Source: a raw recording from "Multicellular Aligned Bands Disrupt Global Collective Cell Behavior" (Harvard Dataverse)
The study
The authors confine primary pig aortic valve interstitial cells to microcontact-printed circular collagen islands, nominally 400 µm across, on polyacrylamide gels of about 20 kPa, and study how the cells organise and behave collectively.

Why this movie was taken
It is one of several 24 h time-lapses of untreated islands, made to follow the cells on an island over time; it was not chosen for what it shows. The cell type is inferred from the paper, as the files are unlabelled. Single panel: grey is phase contrast; red is the authors' overlay, inferred to be propidium iodide (nuclei of dead cells), reportedly applied at the start. Red brightness is uncalibrated and changes across the whole experiment, so fading does not mean recovery or clearance. 50 frames; no clock or scale bar. About 30 min per frame (about 24.5 h in all) and about 1 µm per pixel are inferred. Culture age at the start is unknown; no stimulus is recorded. The crop follows the island, so its drift is partly removed; black margins lie outside the camera field. Grey was divided by each frame's median; abrupt whole-frame focus or shading changes are artefacts.

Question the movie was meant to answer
How do the arrangement, shape and movement of the cells on a confined island change, if at all, over about a day, and where do red-marked cells appear?

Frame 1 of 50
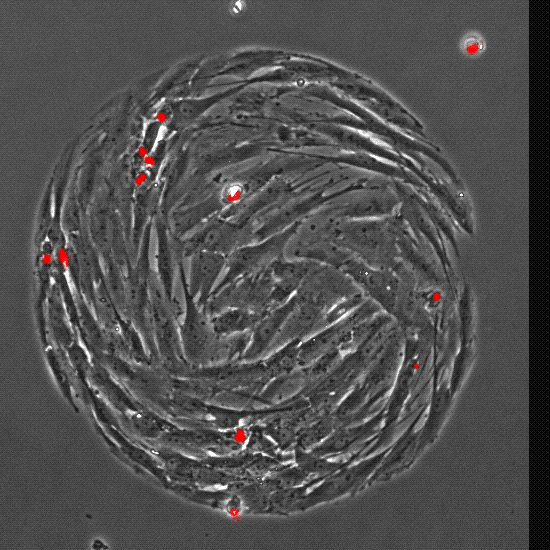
Valve interstitial cells are the fibroblast-like cells that maintain and remodel the collagen matrix of the heart valve leaflet. In other work, stiff substrates push them toward a contractile myofibroblast state, in which actomyosin stress fibres pull on the matrix through focal adhesions and on neighbours through cell-cell junctions. Here collagen exists only inside the printed circle, so the cells can adhere there and not on the surrounding gel. The movie asks whether this confined sheet rearranges, moves together or loses cells over a day.

The cells have already filled the island and organised. At the rim, long, slender cells lie nearly parallel to the boundary in overlapping layers, probably because an elongated cell at an adhesive edge can spread only along it. Farther in, broader, flatter cells turn obliquely inward, giving a swirl-like pattern. A closed rim of aligned cells cannot continue smoothly to the centre, so alignment must break somewhere inside; patches meet there at sharp angles. One frame cannot show whether the swirl rotates.

About eleven presumed propidium iodide spots mark cells with failed membranes, clustered at the upper left, with others near the rim and inside. Some coincide with rounded bodies or bright gaps, so these deaths precede filming; most of the sheet remains spread and unmarked.

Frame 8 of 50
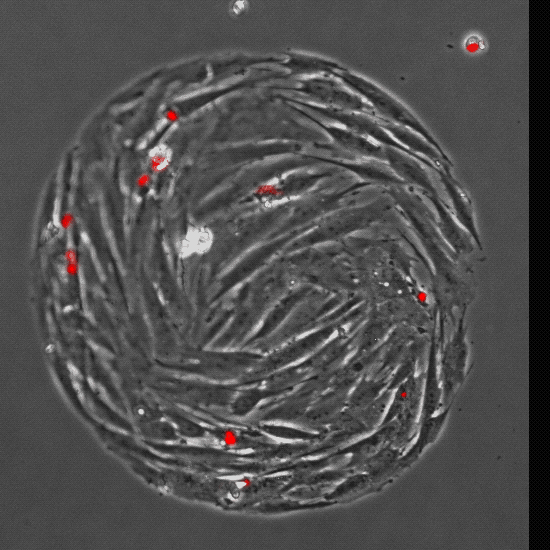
The sheet is alive and moving: over the left and upper parts its cells creep clockwise, while part of the bottom rim slides the other way. Dead cells serve as rough, passive tracers. Over about 3.5 h, those at the left rim, upper centre and lower right end up roughly 30-45 µm clockwise, the lower one only about 10 µm, and the off-island marked body stays put. The upper-central one first travels about 65 µm clockwise in 1.5 h and then drifts halfway back; the bottom-rim spot moves inward. This is uneven streaming, not rigid rotation. Living neighbours probably drag the dead cells along by actomyosin-driven crawling.

Broad central cells with wide, thin margins give way to narrower, more parallel ones. The sharp-angled junction left of centre persists, as expected if the alignment mismatch can shift but not vanish.

Two cells near the lower rim round up in frame 3, one already two-lobed, and are no longer rounded by frame 5. This brief, unmarked rounding is probably mitosis; another cell is rounding left of centre now. No clearly new deaths appear, and two upper-left spots now overlap.

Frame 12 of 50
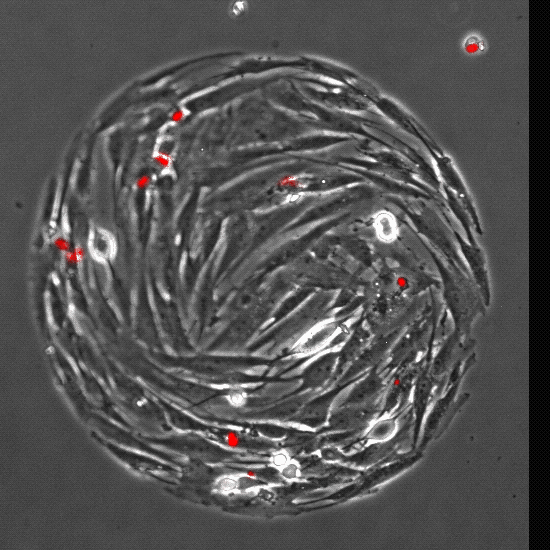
The sheet is now clearly dividing, not just moving. The cell rounding left of centre in the previous note respreads within one frame as two slender cells lying side by side, and the pair remains there, which strengthens the mitosis reading. In other adherent cells, mitotic rounding comes from loosened focal adhesions and a tensed actomyosin cortex. An upper-right cell also rounds and flattens within about an hour. More rounding follows near the lower rim, in the lower centre and beside the left-rim dead cells, and a two-lobed pair appears for a single frame over the lowest upper-left dead cell. The current two-lobed cell right of centre is probably in cytokinesis. None of these explains a new propidium iodide spot, so death is not visibly rising.

The dead cells disagree about direction. The upper-central one travels about 20 µm clockwise, but the right-hand one moves about 25 µm inward and counterclockwise, and the two left-rim markers converge. The living sheet still creeps clockwise over its left and upper parts, while the bottom and lower right slide the other way, so neighbouring streams pull in different directions, with division perhaps adding local disorder. The sharp-angled junction persists.

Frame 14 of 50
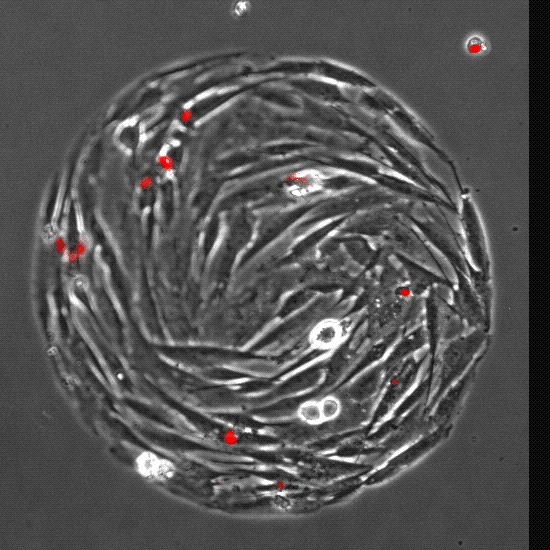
Division continues at several sites, and one cell now shows the sequence clearly. In the lower centre, a spread cell rounds into a smooth oval within one frame and is two joined spheres by the next, as expected if a contractile actomyosin ring is splitting it. Above it, an elongated cell draws in progressively and is now round, probably in mitosis. A cell beside the upper-central dead body rounds in frame 13 and has flattened again. The two-lobed cell right of centre flattens into angular, spread cells, supporting the earlier cytokinesis reading; the rounded bottom pairs also disappear, probably by respreading. The paired, granular bodies at the lower-left rim could be daughters or a blebbing cell. No clearly new propidium iodide spot appears; the extra left-rim lobe may be an overlapping nucleus resolving.

Upper and right-hand dead cells move only about 10 µm clockwise, while a small bottom-rim spot jumps about 30 µm the other way, so local streams still slide past each other. The sharp-angled junction looks blunter, with flatter cells at its apex.

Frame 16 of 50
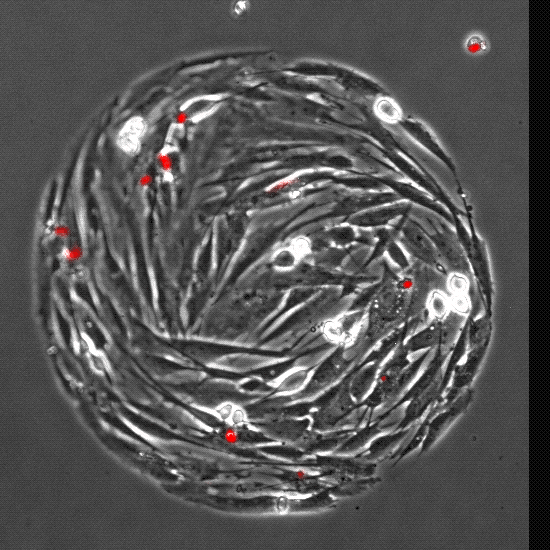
Division has become widespread: within about an hour, at least five sites show rounded or splitting cells, so contact on all sides has not arrested the cycle. Beside the right rim, one cell rounds and then three spheres sit together, probably a joined daughter pair plus a newly rounded neighbour. A central cell goes from rounded to two-lobed, as does one at the upper left, while the upper-right rim cell has just rounded. Another pair appears beside the lower dead cell. The near-simultaneity could reflect partial cell-cycle synchrony or chance.

Exit from mitosis is just as quick. The lower-centre pair flattens within one frame, and the granular lower-left bodies do too, favouring daughters over a dying cell. The oval below the central pair becomes irregular and lobed instead; it may be blebbing daughters or early damage, though it stays unmarked.

No new propidium iodide spots appear. Upper-central, right-hand and bottom markers move about 10-20 µm counterclockwise, while one left-rim marker goes about as far clockwise, so no common rotation emerges. The junction's apex sharpens again as slender cells converge there.

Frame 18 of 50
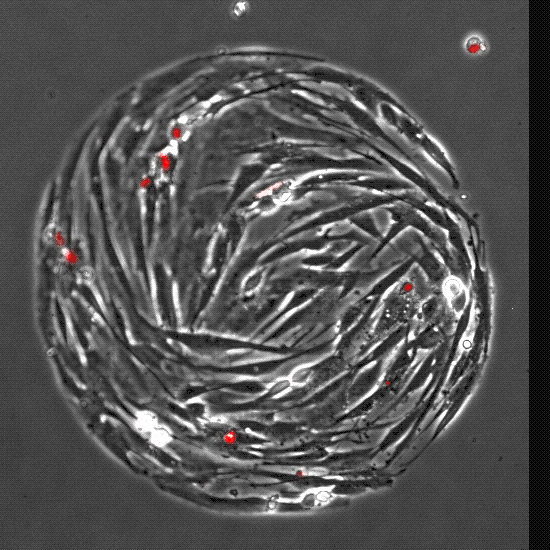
Several divisions finish together, and the daughters rejoin the aligned sheet. The upper-left pair and central pair flatten within one frame. Beside the right rim, the third sphere splits in two, confirming it was a separate mitotic cell; one frame later, only one bright sphere and a flatter neighbour remain there.

New cells also divide: the lower-centre cell rounds, then becomes two tapered daughters lying end to end along their neighbours; a pair beside the topmost upper-left dead cell appears and flattens just as fast; and a bottom-rim cell rounds and becomes paired. In other aligned fibroblast-like sheets, neighbours can guide both division axis and respreading, so proliferation need not destroy the pattern. A bright two-lobed body at the lower left is probably another division.

The lobed body below the central pair becomes a smoother sphere and then disappears, unmarked, favouring respreading over early damage. No new propidium iodide spots appear. Upper dead cells shift about 15 µm counterclockwise while lower markers barely move, so streaming stays local, and the sharp junction persists.

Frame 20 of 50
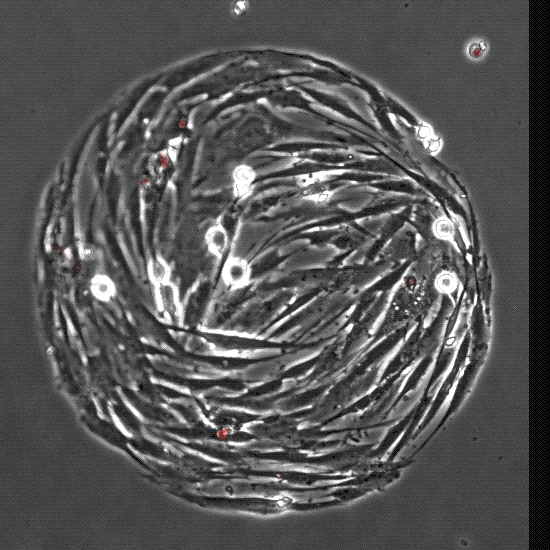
A fresh group of cells is rounding up, several of them around the left-central patch. Just above the sharp junction, a spread cell becomes a large sphere within one frame, then two tapered bodies along the junction's left arm. They are probably daughters re-elongating in the space between aligned neighbours, which may help the junction persist. The upper-right rim cell rounds, then splits into joined spheres, and another sphere stands inside the left rim in both frames.

Other cells near the centre and right rim have just rounded, while one slender cell left of centre draws in more gradually. The earlier lower-left, lower-centre and bottom pairs have already flattened. One right-rim sphere stays round throughout; it is probably a daughter of the pairs seen there that has not respread, or a poorly attached cell.

No new propidium iodide spots appear. The living sheet drifts clockwise across its top, left and bottom, though not on the right. The upper-central dead cell travels about 40 µm that way and the bottom-rim one about 20 µm, but left-rim markers shift slightly counterclockwise, so dead bodies do not simply ride with their neighbours.

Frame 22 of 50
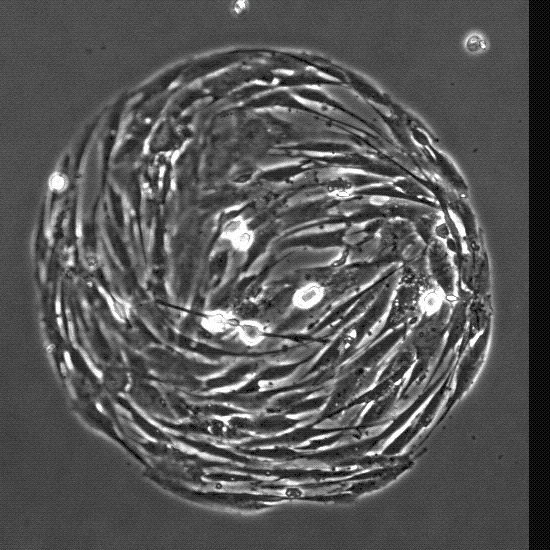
The clearest division yet shows a cell splitting along the axis it held while spread. The long, slender cell on the junction's lower arm draws into a sphere in frame 21 while a thin process still reaches out from each end; now two joined bodies lie between those processes. In other adherent cells, such remnants can guide the spindle, so local alignment may be passed to daughters here. Inward of it, a lens-shaped cell has become a bright oval, probably mitotic.

The earlier group exits: upper-right and central cells flatten, the left sphere becomes lobed then tapered along its neighbours, and the upper right-rim sphere splits and respreads. The lower right-rim sphere remains round, making ordinary quick mitosis less likely. A new left-rim sphere persists for two frames.

Propidium iodide signal fades to undetectable everywhere, even on the off-island body, although marked bodies remain. This is not clearance, and new deaths could now go unmarked. The junction persists.

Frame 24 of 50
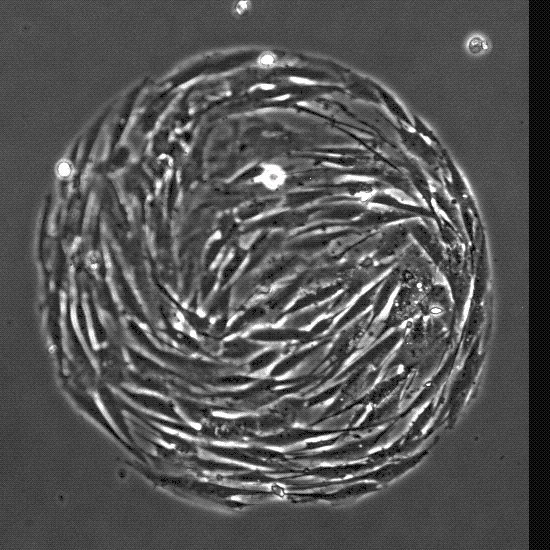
The sheet is taking its newly divided cells back into the aligned pattern. The pair on the junction's lower arm flattens within one frame; the inner daughter first respreads as a spindle along the parent's axis, supporting the idea that division can preserve local alignment. Slender cells then meet at a tighter, sharper apex, so the mismatch survives the turnover. The central oval shrinks and flattens without separate daughters being resolved, so its mitosis remains probable.

The long-lasting right-rim sphere gives way to an angular, spread cell, so it was probably viable and slow to respread. A new upper-central cell rounds within one frame. The compact left-rim sphere persists, and a bright top-rim body appears, lobed then smaller; either could be dividing, loosely attached or dying, because propidium iodide is still undetectable.

Streaming is clockwise around the left, top and right, where upper-central, right-hand and bottom bodies travel about 15-25 µm that way, but the cells of the inner core slip the opposite way and an inner-left body barely moves, so rotation is still not rigid.

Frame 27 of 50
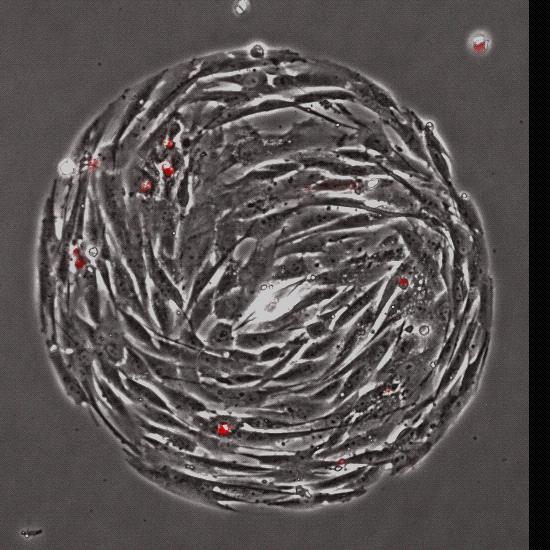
A cell is drawing up at the island's centre, and propidium iodide signal has returned with one addition. In frame 27 a large, bright lens with tapered ends and a textured middle swells between slender central cells where only narrow gaps lay a frame earlier; it is most likely a spread cell thickening before mitosis, though neighbours pulling apart could also brighten the gap.

Propidium iodide becomes detectable again in frame 26, including on the off-island body, as focus sharpens. Most spots match the old pattern, so this mainly reflects detection, not a burst of death. One diffuse spot does not: it lies with dark granules between the left-rim sphere and the upper-left cluster, where none was marked before the blank interval. A cell may have died there unseen, or a left-rim body may have moved. The faint signal stretched along a spindle beside the upper-central body was already there before the signal faded, so it need not be a new injury. The left- and top-rim spheres remain unmarked, which weakens the dying-cell reading.

The rounded upper-central cell flattens over about 1.5 h, consistent with mitotic exit, though daughters are not resolved. The right-hand body continues clockwise about 25 µm, but the bottom one reverses by a similar distance, and the inner core turns the other way. The junction persists, with shorter, angular cells at its apex.

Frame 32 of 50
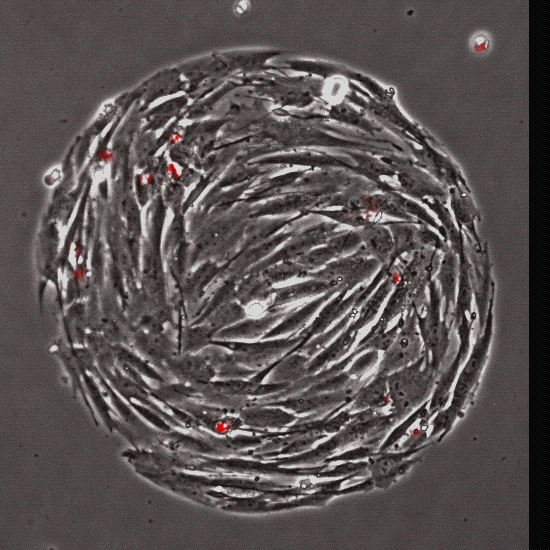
The thickened central cell divides while the sheet keeps drifting clockwise. Its bright body draws into a sphere by frame 28, with sinuous processes left at its ends, and is two joined spheres by frame 29. The daughters then diverge: one respreads among slender neighbours over about 1.5 h, while the other stays round. A lower-left cell rounds and flattens within an hour, daughters unresolved, and an upper-right cell has just rounded.

The long-lived left-rim sphere changes too: by frame 32 it has shrunk outward and part of it carries a faint propidium iodide signal, so it has probably died.

Central cells now form a clearer oblique band between the left junction and a second sharp turn near the right rim. In other confined elongated cells, rim alignment in a disc is accommodated by two half-integer defects [PMC8767198], which probably applies here.

Almost four-fifths of the sheet moves clockwise, fastest at the left, yet the band does not turn with it. The upper-central dead body travels about 35 µm clockwise and inward, with the faint signal gathering beside it, consistent with attached debris or a retracting damaged cell. Most other markers move less. The bottom spot is replaced by one about 75 µm away within a frame, suggesting loose debris rather than crawling.

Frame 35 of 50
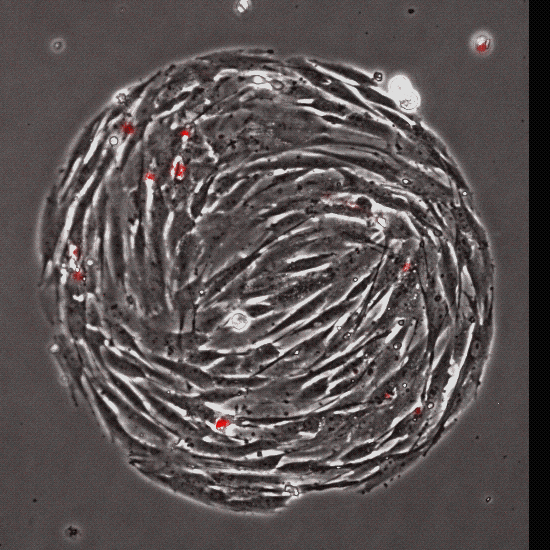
The sheet starts another burst of division while its overall pattern holds. The upper-right mitotic cell flattens within one frame. Right of lower centre, a lens-shaped cell rounds in frame 33, with a bar across it that may be aligned chromosomes, and is flattening by frame 34. Two upper cells then round together; one flattens and the other becomes a small lobed pair. A large two-lobed body now bulges past the upper-right rim, probably a division with little room to spread, though a loose pair landing there is possible.

The round central daughter remains unspread and unmarked, about 3 h after splitting. The long-lived left-rim sphere fares differently: in frame 33 propidium iodide covers its lower part, and by frame 34 it is gone. It probably died and then detached, the clearest death so far.

The faint propidium iodide signal beside the upper-central body stretches again along a spindle, favouring debris dragged by a living cell over a retracting damaged one. The diffuse upper-left marker moves about 35 µm clockwise while lower-right ones drift about 20 µm counterclockwise. Bottom-rim cells draw inward locally, perhaps through contraction.

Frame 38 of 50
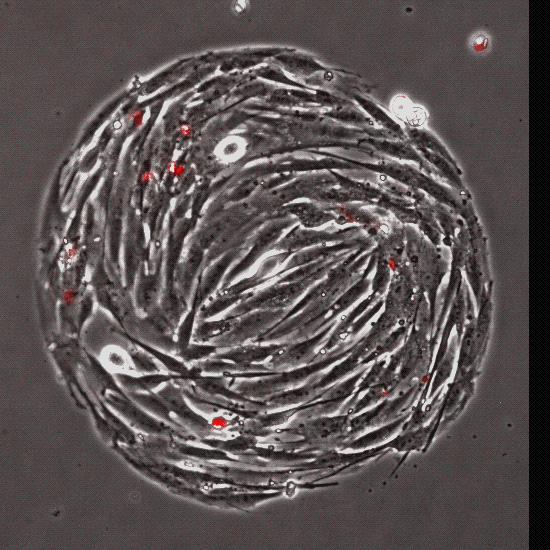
The sheet renews itself while its alignment pattern sharpens. The round central daughter flattens by frame 36 into a granular, spread patch, so it was viable and slow to respread; the upper lobed pair also flattens, supporting division. Frame 37 shows no obvious spheres within the sheet, yet by frame 38 one upper and one lower-left cell have rounded. Each has a dark central bar that may be aligned chromosomes, and a central lens-shaped cell is thickening, probably entering mitosis.

The body at the upper-right rim stays two-lobed for at least 1.5 h and shifts slightly clockwise, which weakens ordinary division and favours a loosely attached pair. Faint propidium iodide specks flicker at its edge in frames 36 and 38, too little to call death.

Slender cells converge more tightly at both the left and right turns. Living cells drift clockwise over the bottom, left and top while the right side slips back. Left-rim markers separate as the lower moves about 20 µm counterclockwise; a lower-right marker moves about 30 µm that way, while an upper-left one goes about 15 µm clockwise, so dead bodies and streams still oppose each other.

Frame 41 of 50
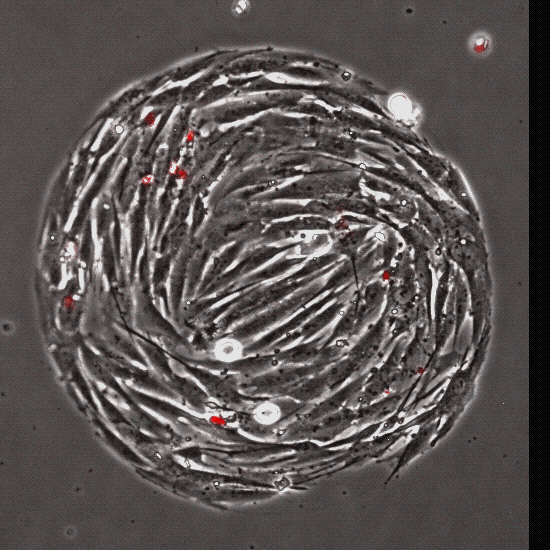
The sheet keeps dividing, and its cells re-enter the aligned pattern quickly. The lower-left cell with the chromosome-like bar becomes two-lobed in frame 39 and is elongating among its neighbours by frame 40, completing the expected mitotic sequence. The thickening central cell is two unequal joined bodies in frame 39, confirming its predicted division. A lobed bright body then appears about 45 µm farther up the oblique band and is flattening by frame 41; a cell already looks thickened there in frame 39, so a neighbour dividing is likelier than the same pair carried along. The upper cell flattens without resolved daughters.

Two more cells round within the last frame, one beside the left junction and one near the bottom marker. The junction's apex looks blunter and granular as cells curve around its outer side, so the defect's local structure changes while the mismatch remains.

Markers move only about 20 µm or less, in opposing directions. The rim pair persists, and no clearly new propidium iodide spot appears.

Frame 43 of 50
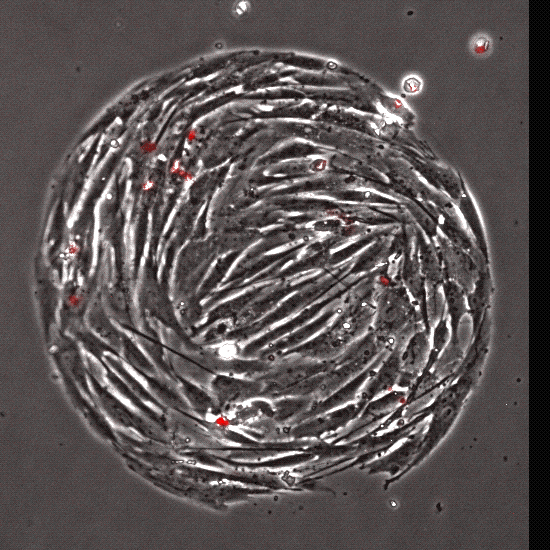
The sheet keeps dividing, but new propidium iodide signal also appears. The rounded cell near the bottom marker becomes two-lobed in frame 42 and flattens into a granular patch by frame 43, as expected for division. A lobed bright body inside the left rim appears and disappears just as fast, probably another division. The sphere beside the junction shrinks without splitting, so its mitosis is uncertain.

The upper-right rim pair becomes jagged in frame 42, then low and spiky. By frame 43, a marked spot sits in its place and a ring-like marked body about as large as one lobe lies just off the island. The pair has probably broken down, one partner detaching and the other collapsing at the rim, but loose dead material could have landed there. A similar marked body appears suddenly in the upper centre, which shows that dead material can also arrive from elsewhere.

An upper-left marker moves about 25 µm counterclockwise while a lower-right one goes about 35 µm clockwise, so opposing streams persist. The right turn sharpens as slender cells converge.

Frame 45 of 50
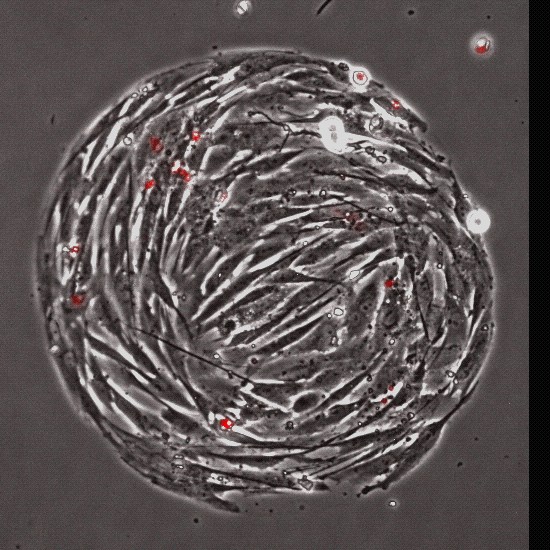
The sheet reabsorbs a rounded cell at the left junction, while loose dead material shifts over it. The sphere beside the junction moves inward about 10 µm, then flattens by frame 45 into a granular, elongated patch within the oblique band. It was therefore viable, but no daughters are resolved, so its division remains unproven.

The ring-like propidium iodide-marked body off the island reaches the rim by frame 44, about 40 µm away, and the upper-centre one probably jumps about 100 µm. Most other markers move only about 10 µm, so these two are loose bodies, not new deaths in place.

In frame 45, a large two-lobed body appears over the upper right and a sphere at the right rim, both unmarked. The upper-right one has dark, branched processes running out along its neighbours, like the remnants left when a spread cell rounds, so it is probably a resident cell in mitosis. The right-rim sphere could be mitotic or a floating cell that has settled. The lower-right edge remains notched inward, probably through local contraction, and the right turn blunts as broader cells replace some slender ones there.

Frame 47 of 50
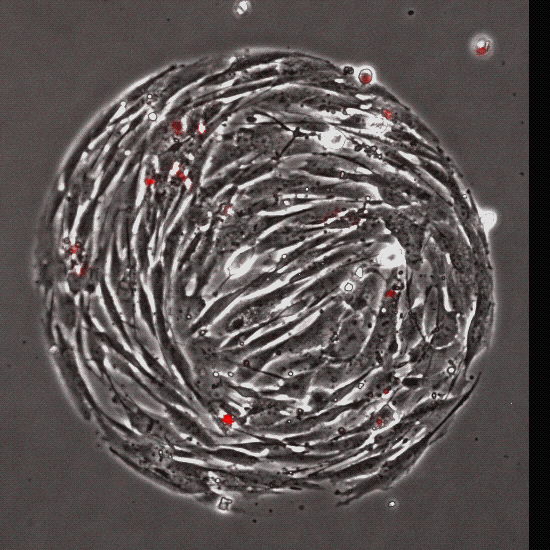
The sheet keeps dividing while its cells slide into tighter alignment. The large two-lobed upper-right body stays in place but reorients by frame 46, still joined to its branched processes, then shrinks to a smaller bright body by frame 47, favouring respreading daughters over floating cells, though neither daughter is clearly resolved. The right-rim sphere gains a dimmer inner neighbour in frame 46 and then bulges outward, smaller; it could be a division against the adhesive edge or a loose cell.

At the right turn, a cell has rounded within the last frame. Near the upper side of the oblique band, another has thickened over both frames into a bright lens with tapered ends. Both are probably entering mitosis, so the turns remain sites of turnover as well as mismatch.

Slender cells form a more continuous arc outside the left junction. An upper-left dead body and the lower left-rim one move about 25-30 µm clockwise, and a lower-right one about 20 µm, while neighbours barely move. Outer cells drift clockwise too, but the inner core slips back, so streaming is still uneven. No clearly new propidium iodide spot appears.

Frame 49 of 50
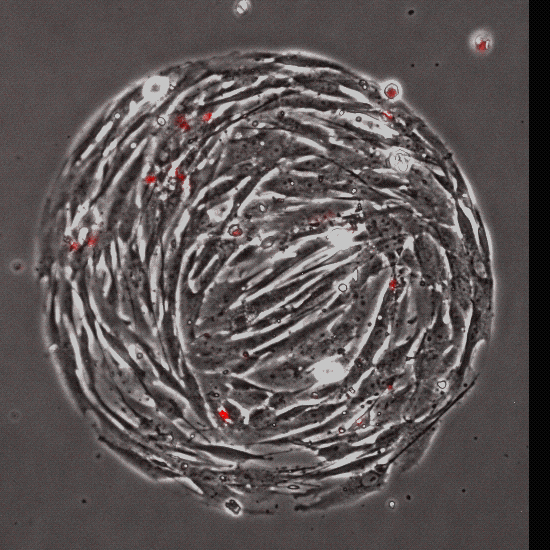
The sheet divides briskly to the end, mostly along or beside the oblique band. The lens-shaped cell predicted to enter mitosis is two joined spheres by frame 48, roughly along its former long axis, and has flattened among its neighbours by frame 49, completing the sequence. A sphere beside it is gone from that spot, while a bright body lies about 45 µm farther along the band; it could be the same cell carried along or another rounding. The cell at the right turn flattens without resolved daughters. Right of lower centre, a cell thickens and then rounds, probably entering mitosis.

The right-rim sphere disappears; respreading or detachment is possible. A sphere appears at the upper-left rim and moves clockwise about 25 µm, and one left-rim dead cell goes about 35 µm the same way over the hour.

Most of the sheet drifts clockwise, fastest in the outer ring, and the ring-like propidium iodide-marked body creeps about 30 µm with it in two steps, suggesting that rim cells now carry this once-loose body. Other markers barely move or oppose the drift. No clear new death appears within the sheet, and both turns persist.

